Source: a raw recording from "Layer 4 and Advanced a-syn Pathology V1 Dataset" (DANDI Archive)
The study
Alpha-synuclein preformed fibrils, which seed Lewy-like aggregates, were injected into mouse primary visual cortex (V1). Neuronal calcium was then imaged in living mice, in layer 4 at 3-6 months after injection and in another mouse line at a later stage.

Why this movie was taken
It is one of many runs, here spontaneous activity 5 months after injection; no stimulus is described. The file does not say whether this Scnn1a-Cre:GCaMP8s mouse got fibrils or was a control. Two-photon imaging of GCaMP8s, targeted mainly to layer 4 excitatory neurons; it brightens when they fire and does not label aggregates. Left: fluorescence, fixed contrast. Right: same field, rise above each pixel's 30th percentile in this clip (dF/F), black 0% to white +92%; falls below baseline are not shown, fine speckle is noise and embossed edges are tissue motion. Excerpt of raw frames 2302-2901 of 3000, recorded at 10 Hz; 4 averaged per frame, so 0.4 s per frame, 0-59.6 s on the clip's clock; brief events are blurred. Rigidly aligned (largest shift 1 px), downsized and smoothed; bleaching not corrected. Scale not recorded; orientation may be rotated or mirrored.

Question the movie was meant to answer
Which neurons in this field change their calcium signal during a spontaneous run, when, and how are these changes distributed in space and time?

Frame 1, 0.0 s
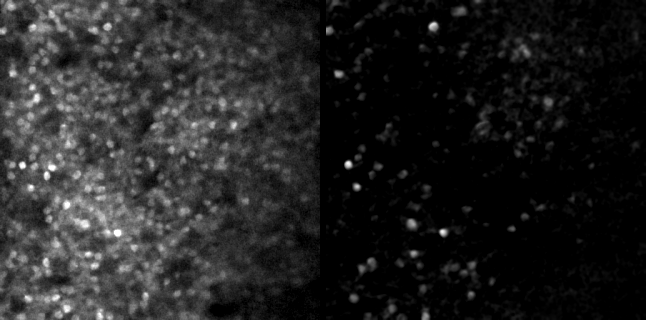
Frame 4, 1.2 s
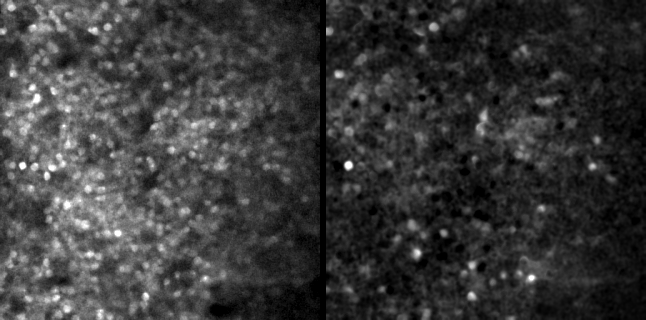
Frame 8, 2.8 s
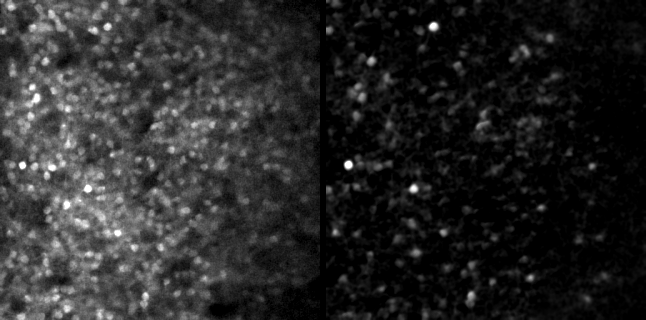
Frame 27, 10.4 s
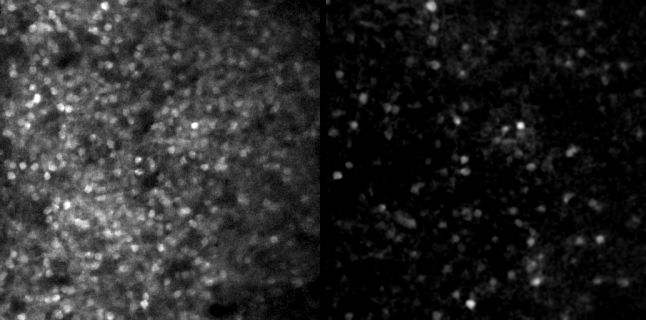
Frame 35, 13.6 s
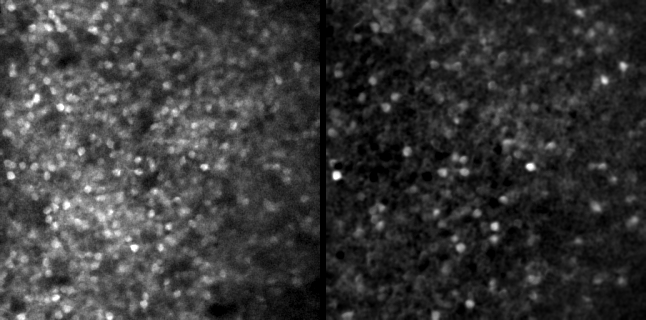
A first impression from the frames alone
Two sets of neurons seem to alternate: some fire in the sparse epochs and drop out of the broad recruitments. The frames show the upper-left-edge neuron raised at 0-13.6 s and again at 38.4-50.8 s. The cluster cell is raised from 6.8 to 20.4 s and again at 45.6-49.2 s. The top-centre neuron is raised from 38.4 to about 51 s, with a return at 54.4 s. None of the three is prominent at 23.6 or 34.0-35.6 s, when the broadest sets are active. Other cells recur together at 23.6, 34-37 and 59.6 s. The top-centre cell becomes the brightest in the area just as the big set disbands. Inference: some neurons may be suppressed or released according to network state, so recruitment would be a switch between subnetworks and not only a gain in activity. The main alternative is slow alternation between two focal depths.

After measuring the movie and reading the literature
Some neurons quieten during slow network upswings
In one minute of spontaneous activity in one mouse's visual cortex, three neurons were at or near their dimmest during a slow period when most of the field was active and brighter before or after it, but most such neurons did not drop at each burst of activity, so a switch between two fixed groups is not shown and the pattern resembles already described slow fluctuations.

The decisive tests of a switch come first. The full 3000-frame run, a depth measure and behaviour are not available. The test that could be run went against the strong claim: of 42 cells that were low in the big event and high after it, only 5-15 fell at each of five other brief recruitments. The reader's two sets do not alternate event by event.

The three named neurons nevertheless behave largely as described. The top-centre cell is dim until about 37 s, then more than doubles as the large set disbands; the upper-left cell is raised early and again from 37 s; the cluster cell is raised from about 4 to 21 s and around 45 s. At 33-36 s all three are at or near their dimmest, in uncorrected soma fluorescence, beside bright surrounds, so subtraction did not make the dips. They are low through one slow state that spans both chosen epochs. The upper-left cell rises in the 12.8-13.6 s event, and two of three, taken alone, are within chance for such slow traces.

Across 230 active cells one slow component takes 25% of variance, above shifted data, with weights of both signs: 30 cells strongly negative, 74 strongly positive and 126 between, a continuum. Coupling rank carries over from 0-20 to 40-60 s at every neuropil setting tried. An excess of opposed pairs appears only when neuropil is subtracted by about half or more, so its size is uncertain. The same cells shifted in time also show more cells low in both epochs than the real data.

Focal depth is unlikely but not excluded. The component is nearly unrelated to lateral shift or sharpness, and the top-centre cell brightens at constant width beside an unchanged neighbour; quiet cells do scatter slightly more between epochs than in controls.

In five other mice, opposed pairs exceed surrogates in three with correction and none without. Reproducible rank in the strict split holds in one at the same setting. Treatment is unrecorded, so nothing bears on synuclein.

The best account is a slow fluctuation with mixed weights. Arousal is a plausible, untested cause. Slow-only anticorrelation, stable between halves and linked to the pupil, is reported in prefrontal cortex by a paper that cites similar V1 populations (PMC6458908); cells silenced when others fire are reported in layer 2/3 during stimulation (PMC11015011). What remains new is an example in layer 4-targeted cells from one minute of one mouse. No source paper was found.

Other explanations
1. Independent slow cells picked because they were high or low at chosen times: about 22% for the three named cells. For: shift p 0.13 and 0.20 in two of three; fewer cells low in both epochs than surrogates. Against: PC1 and rank carry-over exceed nulls.
2. Focal depth: about 8%. For: motion frames near 37.2 s, when two cells rise; quiet cells scatter slightly more between epochs (IQR 0.106-0.120) than in control intervals (0.072-0.085); no z-stack. Against: PC1 correlates 0.12 and -0.04 with lateral shift and 0.13 with sharpness; quiet cells follow their neuropil (median log ratio 0.10 against 0.13); the top-centre cell more than doubles at nearly constant width (2.97 to 3.00 px, centroid shift about 0.3 px) beside an unchanged neighbour. The decisive test, a z-stack or calcium-independent channel, cannot be run.
3. Neuropil subtraction: main cause of the three dips about 3%, since raw signals dip; a substantial contributor to field-wide negative correlations.
4. Active inhibition of a dedicated subnetwork, the reader's reading: about 7%. Nothing here measures inhibition, and the event test goes against a switch at each recruitment.
5. Synuclein pathology: untestable.

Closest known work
Nearest: PMC6458908 (opened). Mouse mPFC spiking: on slow but not fast scales a substantial proportion of neurons is anticorrelated with the population, phases are stable between halves and infraslow changes track the pupil; it cites Vinck 2015 and Stringer 2018 for V1 populations coupled positively and negatively to arousal. Same: opposition confined to slow scales, coupling kept between halves. Differs: area, method, long runs with pupil. Left as new: only an example in layer 4-targeted V1 neurons.
PMC6525101 (Stringer), PMC4460994: not in the open collection; not read.
PMC11015011 (opened): V1 layer 2/3 neurons inactivated when an ensemble is active. Differs: visual stimulation, layer 2/3.
PMC5030095 (opened): V1 layers 2/3 and 4, diverse, context-dependent locomotion responses. Differs: no slow opposed set in the passages read.
PMC6557841 (opened): diverse pyramidal correlation profiles in V1. Differs: no opposed slow set in the passages read.
PMC8643497 (opened): fibril-seeded mice, raised spontaneous activity and whisking synchrony in somatosensory cortex. Differs: no opposed set in the passages read.
PMC13171287 (abstract only): soloists and choristers in macaque.

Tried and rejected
Slow-negative cell count against shifts (16% against 16%; with distant-cell reference 18% against 15-29%): shows no excess, but its positive control also failed (17%), so it has no power. Identity-permutation p values: too liberal; replaced by the rolled-population null. Split at 30 s: cuts the 20-38 s plateau; replaced by gapped splits. Spatial clustering of opposed pairs: none (4.6-11.8% with r<-0.4, no trend with distance). Lateral shift plus time explain 4% of the population trace (median 13% per cell). Saturation: 0.1% of pixels. Could processing make it? The 30th-percentile baseline sets where black falls but cannot create dips in uncorrected soma fluorescence. Averaging to 0.4 s blurs brief events, so 'fast' here means only faster than a few seconds. Excerpting is the serious limit: 60 of 300 s cannot establish stable membership, and the other 240 s are not available.

